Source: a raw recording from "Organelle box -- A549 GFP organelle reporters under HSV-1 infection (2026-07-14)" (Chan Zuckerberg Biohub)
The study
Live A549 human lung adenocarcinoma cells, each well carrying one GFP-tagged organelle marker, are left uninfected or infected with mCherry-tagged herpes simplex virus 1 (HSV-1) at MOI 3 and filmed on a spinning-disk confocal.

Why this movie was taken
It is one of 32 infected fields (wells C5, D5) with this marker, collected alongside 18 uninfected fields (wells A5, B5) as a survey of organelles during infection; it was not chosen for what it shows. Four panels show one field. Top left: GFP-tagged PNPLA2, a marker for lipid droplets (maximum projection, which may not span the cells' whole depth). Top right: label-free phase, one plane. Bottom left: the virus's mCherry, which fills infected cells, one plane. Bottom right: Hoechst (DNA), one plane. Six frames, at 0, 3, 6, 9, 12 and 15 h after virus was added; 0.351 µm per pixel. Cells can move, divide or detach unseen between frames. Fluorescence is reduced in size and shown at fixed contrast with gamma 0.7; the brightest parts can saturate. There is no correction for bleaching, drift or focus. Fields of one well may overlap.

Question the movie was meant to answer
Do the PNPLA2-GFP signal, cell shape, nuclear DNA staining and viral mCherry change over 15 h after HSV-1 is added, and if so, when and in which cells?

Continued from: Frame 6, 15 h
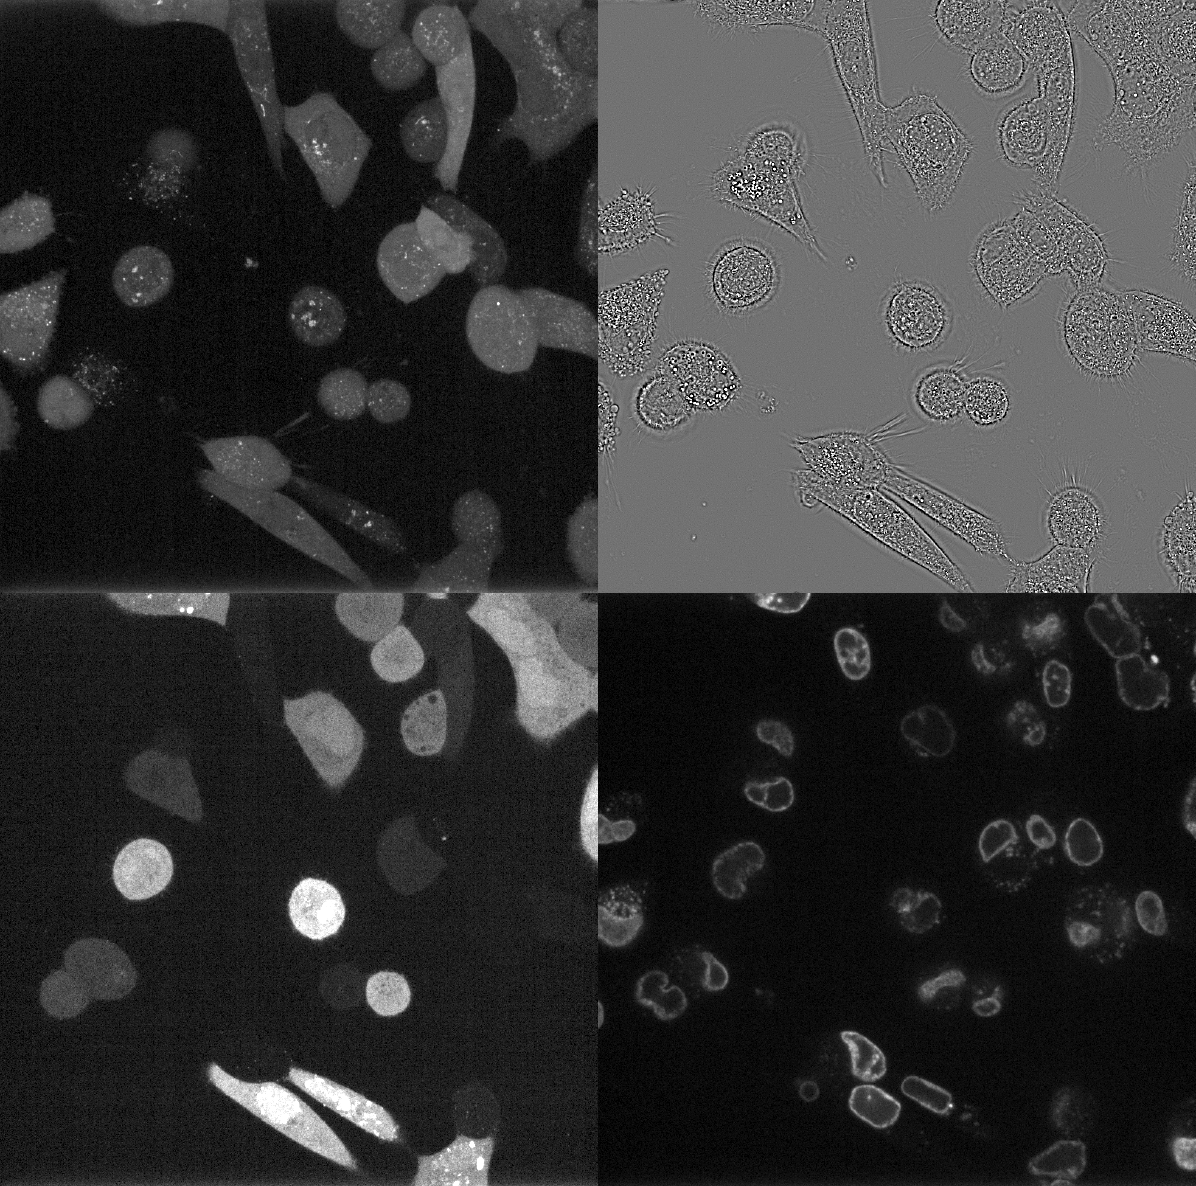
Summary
HSV-1 expresses and replicates its genome in the nucleus, displacing host chromatin to its edge as replication compartments grow (PMC6832731). Here, A549 cells began as a spread sheet, with PNPLA2 lipase on small puncta over a diffuse pool. By 3 h cells were drawing in and gaps widening, without detectable mCherry. Faint mCherry appeared in about five cells at 6 h, compact, tapered and spread alike, in about a third by 9 h and in most by 15 h, so infection became visible out of step between cells; in other work onset varies by more than 3 h even in synchronised infections (PMC5671993). From 6 to 9 h onward, nuclei became hollow or lobed with DNA-stained rims, probably as replication compartments pushed chromatin outward; some did so before clear mCherry appeared. Many cells rounded, leaving retraction fibres, some stayed tapered or spread, and two neighbours appear to have fused by 9 h. PNPLA2 puncta fell by nearly half between 3 and 6 h, then in some cells the lipase formed threads or clumps (9–12 h) and spots or larger round bodies (15 h). Its location says nothing direct about lipid breakdown.

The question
Yes, all four readouts change, and comparison with three uninfected fields ties the main changes to the wells given virus. mCherry is absent at 0 and 3 h and in uninfected wells, first detectable at 6 h, and spreads and brightens through 15 h. Cover by cells falls from about 71% to 32%, starting by 3 h, while uninfected cells spread to about 90%. Clearly hollow nuclei rise from few to about two thirds of those measured, against about a tenth or fewer without virus, sometimes ahead of mCherry. Bright PNPLA2 puncta fall by about three quarters over 15 h, against roughly a third to a half in uninfected fields, where bleaching and flattening also act; rounding hides some puncta in projection. Threads and large clumps recur in two other infected fields, but no comparable tangles were evident in the uninfected ones. These comparisons cannot separate viral gene expression from effects of the inoculum, and three-hour gaps leave exact onset and some cell identities uncertain.

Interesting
First, PNPLA2 seems to pass from puncta through threads to few, larger bodies, at different times in different cells, and puncta loss and threads can appear before mCherry. Droplets may shrink, cluster or merge, or enzyme may move onto ER or aggregate. Astrocytes instead gain droplets by 8 h of HSV-1 infection (PMC8280141), so the lipase signal should not be read as droplet number. I am fairly sure of the pattern, not the cause; a neutral-lipid dye, an ER marker and faster imaging would separate these.

Second, the first positive cell already had a dim, rimmed nucleus with cytoplasmic Hoechst specks at 0 h. Uninfected wells contain similar nuclei, so this look is not itself viral. Dye export, reported in a cisplatin-resistant A549 line (PMC3756282), or cell state might explain it. Two other dim-nucleus cells were mCherry-positive by 9 h, one possibly through fusion, but three cells are too few to link dimness to early infection. Test it by tracking many such cells, with an export inhibitor and an independent DNA label.

Third, mCherry forms nuclear puncta and patches in the tapered cell, then looks strong across its nuclear area, where saturation hides detail, while many other positive cells look mostly diffuse. This could reflect viral assembly sites or reporter aggregation. Unsaturated imaging, with stains for ICP8 and capsid protein, would tell.

